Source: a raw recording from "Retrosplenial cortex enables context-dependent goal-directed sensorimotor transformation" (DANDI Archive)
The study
Thirsty head-fixed mice learn to lick for water within 1 s of a 3 ms whisker deflection, but only during one of two background noises, which alternate every 20 trials. Licking after a 10 ms tone is always rewarded. The authors ask how context changes cortical activity flow from sensation to movement.

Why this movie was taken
It is one of many task recordings, not chosen for what it shows. Left dorsal cortex is imaged through the cleared skull, in one panel: anterior right, lateral up, midline along the bottom. jRGECO1a (mouse line inferred) brightens with neuronal population calcium; single cells are not resolved. Grey shows dF/F minus each pixel's 25th percentile in the clip, -2.3% (black) to +7.3% (white). No haemodynamic, motion or bleaching correction was applied, so blood volume and movement can alter brightness; the top right corner is outside the brain. Each of 200 frames averages 15 raw frames (0.15 s), 0-29.85 s; 27.8 µm pixels, enlarged 2x. Events: 2.9 s whisker deflection in brown noise (whisker rewarded), first lick ~3.2 s, water; 25.4 s tone in pink noise (whisker not rewarded), first lick ~25.7 s, water. Other movements are not listed.

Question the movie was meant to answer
Where and when does cortical fluorescence change around the whisker, tone and licks, and at other times?

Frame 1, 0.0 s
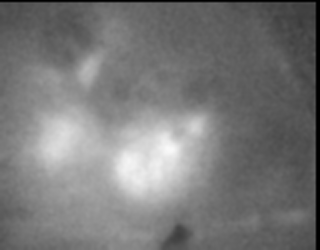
The left dorsal cortex is a sheet of interconnected areas: visual and retrosplenial cortex posteriorly, whisker, limb and orofacial somatosensory cortex in the middle, and motor areas anteriorly. When neurons fire, calcium enters through voltage-gated channels and brightens jRGECO1a, so each patch reports a local population, including its dendrites and axons. In other work, a whisker deflection travels through brainstem and thalamus to barrel cortex, then to secondary somatosensory and whisker motor cortex; licking engages the tongue-jaw motor cortex more anterolaterally. The experiment asks how brown or pink noise, which signals whether the whisker is worth a lick, alters that flow.

The cortex is already active and regionally uneven, nearly 3 s before the whisker deflection. The strongest signal fills a lobed central territory, with a small spot at its anterolateral edge, probably limb and trunk sensorimotor cortex. A second patch lies posteriorly, probably in visual cortex, and a weaker one posterolaterally, possibly near auditory cortex. The presumed barrel field, just lateral to the central territory, and frontal cortex are much dimmer. This pattern could accompany an unlisted body movement or a spontaneous shift in arousal; blood volume may contribute too, and one frame cannot separate these.

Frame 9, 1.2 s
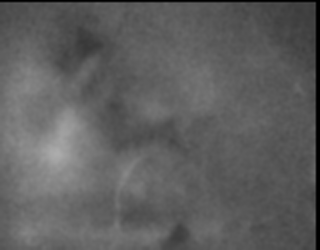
The burst in presumed limb and trunk cortex ends before the whisker stimulus, leaving the posterior, probably visual, cortex as the most active region. The decline is stepwise: the central signal drops sharply between 0.2 and 0.5 s, recovers slightly at 0.6 s, then collapses between 0.8 and 1.1 s. During the partial recovery, activity extends anterolaterally in an arc around the dimmer presumed barrel field, possibly through forelimb and face representations. The posterior patch fades more slowly and less completely.

Firing has probably fallen, letting pumps and buffers clear calcium from the neurons; this would fit the end of a brief movement or spontaneous episode, though no behaviour is shown. Blood inflow after activity could deepen the dimming. The thin curved line now crossing the former central patch is probably a vessel, and the anterior midline streak that comes and goes probably reflects vessels or brain movement rather than a neuronal wave.

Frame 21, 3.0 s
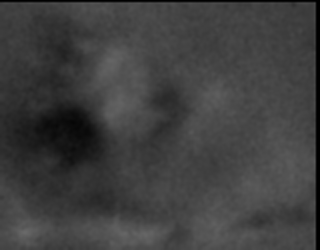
The whisker deflection at 2.9 s has just reached cortex: an elongated patch of calcium signal now runs from the presumed barrel field laterally into presumed secondary somatosensory cortex. Both areas were near -0.3% one frame earlier and rise together to about 1.2%, so thalamic input has probably recruited their neurons within about 0.1–0.25 s, before the first lick at about 3.2 s. In other work these two areas also respond first, before whisker motor cortex (PMC8285666). A fainter spot anterior to the patch is probably in orofacial cortex. Frontal cortex gains only about 1%, diffusely, so this frame shows no clear spread to whisker motor cortex.

Before the deflection, cortex changed region by region. Presumed forelimb cortex fell almost to the display floor at 1.5 s and recovered slowly, while the posterior, probably visual, patch strengthened, broadened by 1.8 s, then fragmented and faded, leaving most of cortex quiet by 2.7 s.

Visual cortex then fell by about 2% within one 0.15 s step to become the darkest area, too fast for blood inflow to be the likely main cause. Rewarded whisker trials in other recordings from this dataset lack this drop, so a coincident local pause in firing is likelier than suppression by the whisker.

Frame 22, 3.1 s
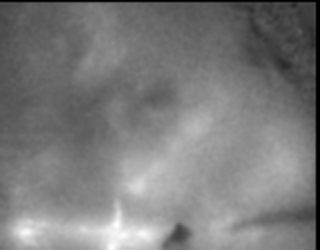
Around the first lick (about 3.2 s), the signal stops being local to whisker somatosensory cortex and rises across nearly all of dorsal cortex within one 0.15 s step. The rise is strongest in a diagonal band through presumed limb and trunk sensorimotor cortex and in a broad anterior territory, probably frontal motor cortex. This fits recruitment of motor and body-related populations as the mouse turns the whisker input into a lick, although the timing cannot separate a motor command from feedback about the movement.

The presumed barrel field is still climbing, from about 1.2 to 2.2%, but no longer dominates because its surroundings gain more; only the lateral end of the patch, probably secondary somatosensory cortex, stands out. The posterior, probably visual, region brightens from its low but remains relatively dim.

Part of this rise is probably not calcium. The midline vessels become sharply bright or dark, and texture appears even outside the brain, so the brain probably shifted as the mouse moved. The midline peak should not be read as the strongest neuronal response.

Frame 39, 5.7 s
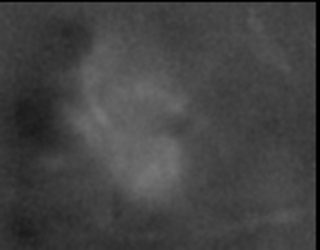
The activation around the lick peaks at 3.3–3.5 s, then winds down unevenly, leaving somatosensory cortex as the main active territory. At 3.3 s a focus in presumed limb and trunk cortex reaches the top of the display range, and presumed auditory cortex lights up as a cluster of foci that reaches about 5% at 3.45 s and fades by 3.9 s. This auditory burst comes with the lick rather than the deflection, so the sound of water delivery or licking, or the movement itself, could drive it.

Frontal motor cortex stays raised, outlasting the whisker input, and rises slightly again at 4.2–4.8 s. Presumed orofacial cortex peaks at 4.2 s at about 4%, as expected if licking or swallowing continues, though later lick times are not listed. Both are dim by 5.7 s.

The presumed barrel field is relatively dark at 3.6 s but has joined the active limb and trunk territory by 5.7 s. That return is too late for the 3 ms deflection to drive directly; whisking or body movement could explain it. Presumed visual cortex is raised to 3.8 s, dark at 4.4 s, flares at 4.8 s and darkens again, so suppression or delayed blood inflow are both possible.

Midline and frontal vessels reverse contrast by 5.7 s, supporting brain movement during the lick period; some global dimming may therefore not be calcium.

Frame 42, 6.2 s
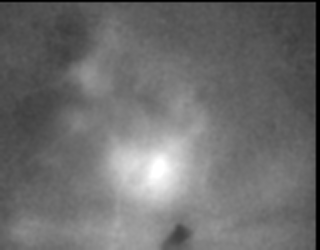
Presumed limb and trunk sensorimotor cortex launches a new, strong burst about 3 s after the whisker deflection, so the stimulus cannot be driving it directly. The territory strengthens slightly by 5.8 s, then climbs steeply through 6.0 and 6.2 s, when a compact anterior focus reaches the top of the display range. A rise lasting several tenths of a second suggests sustained firing rather than one brief sensory volley. Limb or postural movement is the likeliest cause, through motor drive, sensory feedback or both, but none is listed.

The presumed barrel field barely shares the surge so far: it rises only from about 1.4 to 2.2%, while an arm of activity extends anterolaterally around it, possibly into forelimb cortex. A small patch at its posterolateral edge reaches about 2.8% at 6.0 s and then holds while limb cortex keeps climbing, so these areas are not simply rising together. Posteromedial, possibly retrosplenial, cortex brightens by 6.2 s; midline vessel movement may add to that signal.

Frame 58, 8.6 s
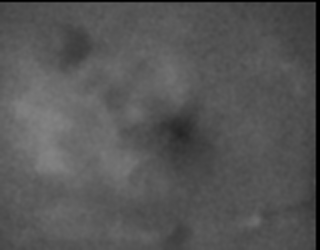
The presumed limb and trunk sensorimotor cortex sustains its burst for more than a second, then shuts down, and the barrel field is drawn in strongly on the way. Limb cortex stays near the top of the range through 7.4 s; its peak extends anterolaterally toward presumed forelimb cortex at 7.2 s, then moves to the posterior part from 7.4 s as the burst ends, so different subpopulations probably lead at different moments of a continuing movement. The presumed barrel field climbs from about 2% at 6.2 s to nearly 5% at 6.9 s, above its level just after the whisker deflection, though it remains below limb cortex. Whisking that accompanies the body movement could explain this. The posterolateral patch peaks later, at about 5% at 7.4 s.

The burst drops steeply between 7.4 and 7.8 s, lingers weakly to 8.3 s, and is mostly gone by 8.6 s. Posterior, probably visual, cortex is dark at 6.9 s but peaks at 8.3 s and remains among the brightest areas, repeating the earlier shift after a burst; this could reflect a change in behavioural state.

Presumed forelimb cortex now falls well below its surroundings. Reduced firing or delayed blood inflow could explain this.

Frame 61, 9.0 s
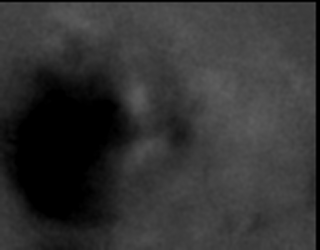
Posterior cortex, mostly presumed visual cortex and possibly part of retrosplenial cortex, abruptly loses its signal, probably because a large population falls nearly silent together. It fades modestly through 8.9 s, then drops below the display floor within one 0.15 s step, so its true depth is hidden.

This ends a sequence of dips. The low in presumed forelimb cortex shifts posterolaterally by 8.7 s, dimming spreads through limb, trunk and medial cortex by 8.9 s, then posterior cortex collapses as small limb patches partly recover and frontal cortex stays steady. A travelling down state, a brief network silence known from quiet or drowsy cortex, could produce this order, though arousal is unmeasured.

The speed and shifting position make delayed blood inflow, suggested at 8.6 s, less likely as the main cause. The broad, smooth territory without vessel displacement argues against simple brain movement, but without haemodynamic correction, silence is not proven.

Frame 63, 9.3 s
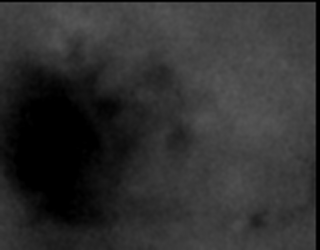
Posterior cortex does not stay silent: presumed visual and retrosplenial populations regain part of their signal by 9.2 s, still about 1% below baseline, then collapse below the display floor again by 9.3 s. As they recover, the deepest low sits at the anterolateral edge of the former dark territory, in the presumed barrel field, where two small active patches have vanished nearby. This low partly lifts as posterior cortex darkens again. Frontal and far posterolateral cortex change little.

The 9.0 s collapse therefore did not end the sequence, and a single travelling down state no longer suffices. Repeated, regionally staggered pauses in firing are more likely, perhaps a slow rhythm. In other work, awake head-fixed mice show bouts of oscillation near 5 Hz in visual cortex, shared with retrosplenial cortex (PMC12894671); two lows about 0.3 s apart would be somewhat slower, and 0.15 s averaging cannot resolve the rhythm reliably.

Such a rapid rebound further weakens delayed blood inflow as the main cause, although a slower vascular component may remain.

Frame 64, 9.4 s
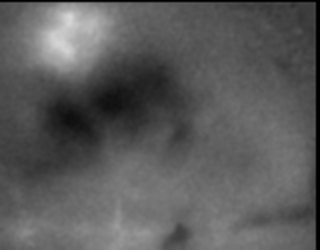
Presumed auditory cortex, far posterolateral, switches on strongly within one 0.15 s step, ending the run of dips with a focal burst. It was near baseline at 9.3 s; now two or more bright foci lie within one patch, reaching about 5.5%, as strong as the burst that accompanied the whisker-trial lick and perhaps in separate auditory fields. A sound is a likely cause. The background noise changed from brown to pink at some point between the two listed trials, so this could be the response to that switch, but its time is not given. A self-made sound or spontaneous burst is also possible.

Presumed visual and retrosplenial cortex largely recover from the floor, and medial and frontal cortex brighten broadly, as an arousal response might produce. Shifted midline vessels suggest that the mouse also moved, so part of this rise may not be calcium.

The presumed barrel field and adjoining lateral visual cortex remain low. Inhibition by the new input is possible, but a continuing staggered pause would look similar.

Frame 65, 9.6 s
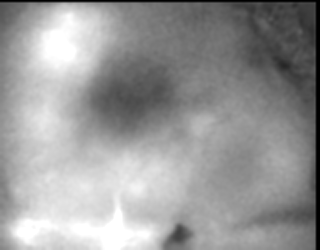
Presumed auditory cortex leads and much of posterior cortex follows: after switching on alone at 9.4 s, the auditory population now strengthens beyond the display ceiling while presumed visual and retrosplenial cortex surge within one 0.15 s step. This order fits a sound followed by a wider arousal or startle-like reaction. In other work, sound-evoked activity in mouse visual cortex largely reflects the body movements that sounds trigger. A rebound from the preceding lows could add to it.

Lateral visual cortex, among the lowest areas at 9.4 s, joins the rise, so any suppression there was brief. The presumed barrel field remains the low point of cortex; it brightens, but only about as much as frontal cortex, perhaps sharing a global increase rather than being specifically recruited. A small focus appears in presumed limb cortex.

The saturated midline vessels and the texture emerging outside the brain indicate a stronger brain shift, so part of the broad rise is probably not calcium.

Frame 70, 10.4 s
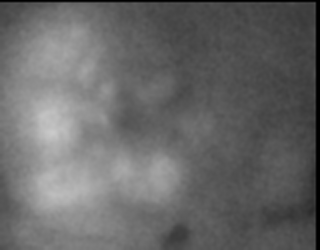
The response passes through cortex in sequence, then winds down. Presumed auditory cortex is already weakening by 9.8 s as a lateral focus in presumed visual cortex exceeds the display ceiling, and a focus in presumed limb and trunk cortex, just emerging at 9.8 s, peaks at 9.9 s. This order supports a sound followed by an arousal or startle-like movement, with the limb peak perhaps carrying motor drive or body feedback, though neither sound nor movement is listed. Separate local peaks also argue that brain shift alone did not produce the surge.

Frontal cortex fades quickly after 9.9 s, while the midline vessel artefact and the texture outside the brain disappear, so the movement has probably ended and part of the global fall is not calcium. Posterior and limb populations remain moderately active at 10.4 s.

The presumed barrel field stays near 1% through 10.1 s, then rises to about 2.5% at 10.2 s while most other areas are falling, strongest along its posterior edge. This is renewed local firing rather than only fading surroundings; late whisking or release from a pause could explain it.

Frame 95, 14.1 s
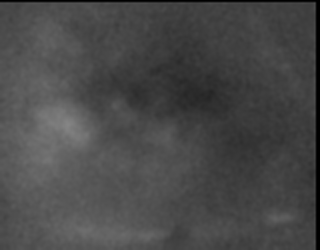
Cortex settles from the broad surge into weaker, local activity, broken by two brief broad rises, with presumed barrel and visual cortex tending to alternate. By 10.9 s posterior and limb signals have mostly collapsed while a patch within the barrel field strengthens. It weakens by 11.6 s and becomes a compact focus at 12.3 s. At 12.8 s auditory, limb, medial and frontal cortex rise together for about 0.15–0.3 s while a low opens in the barrel field, and presumed visual cortex leads at 12.9 s. The barrel field recovers at 13.5 s while a sharp low forms in medial visual cortex. A second broad rise at 13.8 s, strongest in limb and midline cortex with midline vessel contrast, precedes another barrel low at 14.1 s. No event is listed, so brief movements could drive the broad rises, and whisking or spontaneous firing the barrel patches. The exchange may reflect staggered pauses in quiet cortex or competition between sensory networks.

Presumed auditory cortex stays active, with a peak at 12.8 s, until about 13.4 s, then fades. That could fit an adapting response to a noise switch, but a new noise would continue, so ongoing sound alone does not explain the decline. The barrel low at 14.1 s extends anteriorly amid general dimming, probably lower overall firing, perhaps with a vascular contribution.

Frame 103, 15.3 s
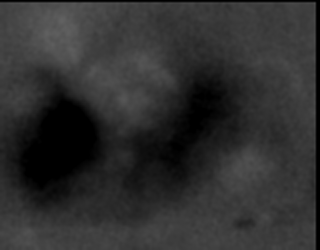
Presumed visual and limb cortex fall into another staggered run of dips, similar to that at 9 s, probably local populations pausing together. From 14.3 to 14.8 s visual and barrel populations are both active, and signal spreads from the barrel field into limb and frontal patches; this weakens the alternation proposed at 14.1 s.

By 15.2 s a compact low has opened in presumed visual cortex, with shallower ones posteromedially and in the lateral barrel field, while limb foci stay active. Within 0.15 s the visual low expands below the display floor and a diagonal low replaces the limb foci, just as the lateral barrel field recovers. Presumed auditory cortex and a frontal patch are spared.

Such local reversals, without broad vessel displacement, favour regionally timed pauses over delayed blood inflow or brain shift. Local inhibition or withdrawn thalamic drive could cause them. No listed event coincides, and clipping and missing haemodynamic correction leave the depth of silence uncertain.

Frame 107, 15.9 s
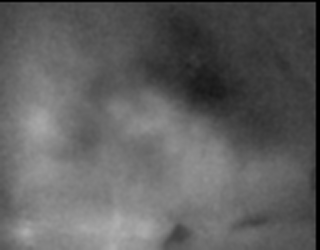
Cortex comes out of the staggered pause region by region, then enters a broad active state, probably aroused or moving. At 15.5 s presumed visual cortex is still silenced, but a focus within or beside the medial barrel field brightens and the diagonal limb low splits into medial and anterolateral parts. Visual cortex then refills quickly from its margins, leaving only a small low by 15.6 s, and its posterior edge becomes strongly active by 15.8 s. The medial low fades more slowly, with limb cortex brightening beside it. Different refill times suggest local networks restart separately, perhaps with returning thalamic drive or rebound excitability.

By 15.9 s signal rises across posterior, medial and limb cortex and absorbs the barrel focus. Midline vessels also shift contrast, so movement probably adds to this last step, but recovery began before that.

Presumed forelimb or orofacial cortex lags: its low spreads toward frontal cortex and has only partly lifted, so any movement is not engaging all sensorimotor areas equally. No listed event explains the restart.

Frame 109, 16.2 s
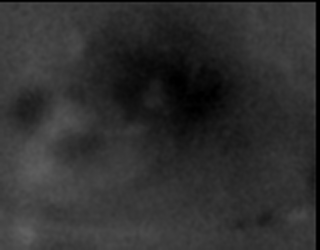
Cortex falls back into a staggered pause almost at once, so the broad activation at 15.9 s was a brief surge rather than the lasting active state I suggested. By 16.1 s posterior, medial and limb signals have dropped together, while the low in presumed forelimb or orofacial cortex grows posteriorly into the barrel field. By 16.2 s it covers most of both, leaving a slightly brighter island near the former medial barrel focus. That low therefore belonged to the next pause as much as to a delayed recovery.

Presumed visual cortex pauses in pieces: the residual low deepens, and a second opens near the posterior focus that was strongly active at 15.9 s, with a more active strip between them. Adjacent populations are probably switching off at different times, through local inhibition or reduced excitatory drive.

The midline vessel contrast also weakens, so the end of a movement may explain part of the global fall, but not these separate lows. A slower vascular contribution remains possible.

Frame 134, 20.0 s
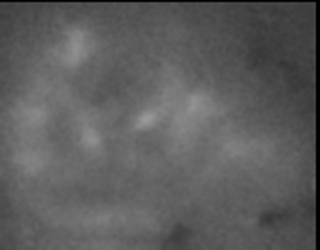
Cortex keeps pausing one region at a time for about 3 s, then returns to broad activity by 20.0 s. Presumed limb and forelimb cortex stay deeply low to 16.5 s. Presumed visual cortex is active again by 16.8 s while a low appears in retrosplenial cortex. At 17.4 s retrosplenial and limb populations are active, yet presumed forelimb or orofacial cortex is again deeply low, with a sharp edge and an extension toward frontal cortex. That low fills by 18.2 s as a barrel patch becomes active, but reopens as a smaller spot at 18.3 s. A brief rise in limb, barrel, medial and frontal cortex follows at 18.5 s. At 19.4 s compact lows sit in visual and retrosplenial cortex while presumed auditory cortex is active.

Lows recur in the same places, so local circuits, perhaps with their thalamic partners, probably switch as semi-independent units. The lows shift between frames, but whether they travel or form separately is unclear.

From 19.5 s presumed orofacial cortex climbs first, and by 20.0 s all these areas have risen, with foci in auditory, visual and limb cortex and the strongest, about 3%, in orofacial cortex. A face or jaw movement or arousal could explain this, though neither is listed; blood volume or brain shift may add to the diffuse rise.

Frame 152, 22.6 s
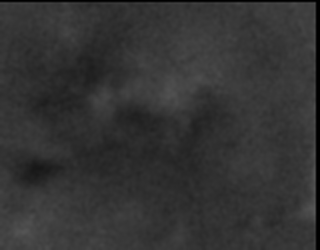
The broad activation becomes an orofacial one before it ends, then cortex returns to regional pauses at a lower overall level. At 20.1 s a focus in presumed orofacial somatosensory cortex reaches about 4%, with a band running forward into presumed tongue-jaw and lateral frontal motor cortex. Licking or jaw movement is a likely cause, though none is listed. The global rise is gone by 20.4 s, leaving small patches in and beside the barrel field, but the orofacial focus returns at 20.6–20.7 and 21.6 s, as repeated face movements would produce.

Presumed auditory cortex joins the on-off pattern: its modest 20.0 s focus becomes a broad low by 21.3 s while visual cortex is active, then it is active again at 21.8 s as visual cortex weakens, and fades by 22.6 s. No sound is listed, so such modest bursts may arise internally, with movement or from self-made sounds.

The barrel field holds a deep low at 21.3 s, which lies further posteriorly at 21.8 s and shrinks between active strips by 22.2 s. A travelling pause or two separate ones could explain this. By 22.6 s lows are scattered through visual, lateral and limb cortex, probably quiet wakefulness, though slow blood-volume change may contribute to the general dimming.

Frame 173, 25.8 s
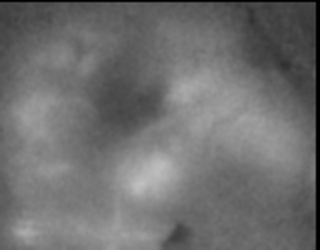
The tone at 25.4 s reaches presumed auditory cortex first: paired foci appear there at 25.5 s, within about 0.1–0.25 s, while frontal and orofacial cortex stay near baseline. Around the first lick, at about 25.7 s, the auditory foci reach about 3% and presumed orofacial, tongue-jaw and lateral frontal motor cortex rise by about 2% in one step. By 25.8 s the strongest focus fills presumed limb and trunk cortex, visual cortex has joined and the auditory signal is falling. This order fits a sound turned into a lick, although motor drive and feedback from the movement cannot be separated.

The presumed barrel field fades from 1.2% at 25.4 s to 0.1% at 25.7 s and remains the low point at 25.8 s. That supports the patch at 3.0 s being whisker input rather than a general prelude to licking.

Between 22.6 s and the tone, cortex was mostly quiet. Presumed auditory cortex showed a weaker burst, about 2%, at 23.1 s without a listed event; most areas then dimmed at 23.9–24.6 s, with a deep medial, possibly retrosplenial, low at 24.2 s, and presumed visual cortex became active from 24.8 s.

Displaced midline vessels at 25.7–25.8 s suggest movement adds to the diffuse rise.

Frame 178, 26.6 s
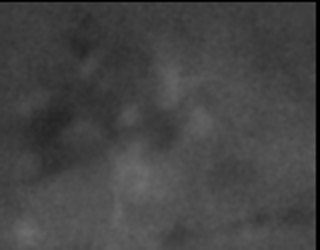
Broad activation around the tone-trial lick collapses in stages, leaving limb and trunk cortex as the last strong territory before regional pauses return. Presumed visual cortex and the orofacial-to-frontal band weaken by 25.9 s; the frontal signal has halved by 26.1 s, about 0.4 s after the first lick, and is mostly gone by 26.6 s. Presumed auditory cortex is back near baseline by 26.1 s, as expected for a 10 ms tone. Frontal cortex stayed raised longer after the whisker-trial lick, but unlisted later licks and brain movement make that comparison weak.

The limb focus dips at 26.1 s, then partly recovers at 26.3–26.4 s with a compact focus beside it toward presumed forelimb cortex. This second phase probably reflects continuing limb or postural movement, and both foci drop by 26.6 s.

The barrel low fades mainly because its surroundings dim, although a small patch inside it is active by 26.6 s. Meanwhile presumed visual cortex develops a low at 26.4 s that deepens and widens by 26.6 s, resembling the earlier staggered pauses. Weakening midline vessel contrast suggests that movement ends too, so part of the general fall may not be calcium.

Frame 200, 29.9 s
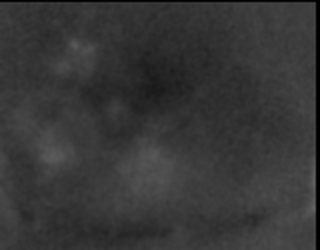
Cortex ends the recording in the same regional on-off pattern it showed between trials, so the tone and lick interrupted it only briefly. The low in presumed visual cortex falls below the display floor at 26.7 s and stays deep to 27.5 s while limb, barrel and forelimb populations stay moderately active. It shrinks by 27.6 s, with a compact focus at its anterolateral edge.

Presumed limb and trunk cortex then bursts, rising from about 0.4 to nearly 4% between 27.6 and 27.9 s, with an anterolateral arm and a posterolateral patch, the same arrangement as the burst at 6–7 s. Visual cortex is still low at 27.8 s and joins only at 28.1 s, so limb cortex leads; a limb or postural movement is a likely cause, though none is listed. Frontal cortex stays dim, unlike around the licks.

At 28.8 s a low lies in presumed forelimb cortex and another posteromedially in visual cortex. Limb cortex peaks again at 29.1 s, with visual cortex following at 29.3–29.4 s, then both weaken as the forelimb low spreads by 29.9 s. Such reversals favour local pauses in firing, probably shaped by thalamic drive and inhibition. The dark posterior midline strip persists longer, so blood volume or vessel shift may explain it.

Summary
Dorsal cortex works as connected sensory and motor areas whose local populations bring in calcium as they fire, shaped by thalamic input, inhibition, movement and arousal. In this clip, presumed limb and trunk cortex was active from the start (0.0 s) and quiet by 1.1 s. The whisker deflection at 2.9 s was followed by a modest patch in the presumed barrel field and secondary somatosensory cortex (3.0 s), a rise across nearly all cortex around the first lick (3.1 s), and a presumed auditory burst (3.3–3.5 s). Limb and trunk cortex burst again at 6.0–7.4 s and drew in the barrel field, probably with an unlisted movement. Staggered lows crossed limb and posterior cortex at 8.6–9.3 s; presumed auditory cortex then switched on at 9.4 s, followed by a posterior surge at 9.6 s. From about 10.9 s regional lows and recoveries dominated, with brief broad activations at 12.8, 13.8, 15.9 and 20.1 s, the last strongest in orofacial cortex. The tone evoked auditory foci (25.5 s), then orofacial, frontal and limb activity around the lick (25.7–25.8 s), which had largely collapsed by 26.6 s. Regional switching continued to the end, with another limb burst at 27.9 s.

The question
The movie answers this partly. After the whisker deflection, fluorescence rises in the presumed barrel field and secondary somatosensory cortex at 3.0 s, then across limb, trunk and frontal cortex at 3.1 s. After the tone it rises first in presumed auditory cortex (25.5 s), then in orofacial and frontal cortex (25.7 s) and most strongly in limb cortex (25.8 s), while the barrel field stays low. Equally large changes occur without listed events (0.0, 6.2, 9.6 and 16.2 s). Vessel displacement shows that brain movement contaminates the lick periods, and blood volume is uncorrected. With one trial of each type, differing in stimulus as well as noise, the movie cannot show a context effect or separate motor command from feedback.

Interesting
1. Presumed visual, barrel and forelimb cortex repeatedly darken and recover separately, sometimes within 0.15–0.3 s (9.0–9.3, 15.2–16.2 s). These may be local down states. A calcium-insensitive recording from another mouse shows vessel contrast, broad drift and flicker at the brain's edge but no such compact lows, so I am fairly confident that the switching is not only blood or movement, and less so that neurons fall silent. Unaveraged frames with haemodynamic correction, electrode recordings and pupil tracking would test this.

2. Presumed auditory cortex bursts at 9.4 s, before the visual surge (9.6 s) and limb peak (9.9 s). This could be a response to the noise switch followed by arousal or movement. Confidence in the order is moderate; in the cause, low, because a similar burst accompanies the whisker-trial lick (3.3–3.5 s) and weaker ones occur at 20.0 and 23.1 s without a listed sound. Aligning many sessions to switch, valve and lick times and video would help.

3. The barrel field stays low while its surroundings surge at 9.6 and 25.8 s, yet it reaches nearly 5% during the limb burst at 6.9 s, above its level after the deflection. The surges may differ in whisking, or licking may come with local inhibition; a tone-trial lick in another mouse also leaves the barrel field low. Confidence in the contrast is moderate, in the cause low. Whisker tracking and interneuron imaging could separate them.

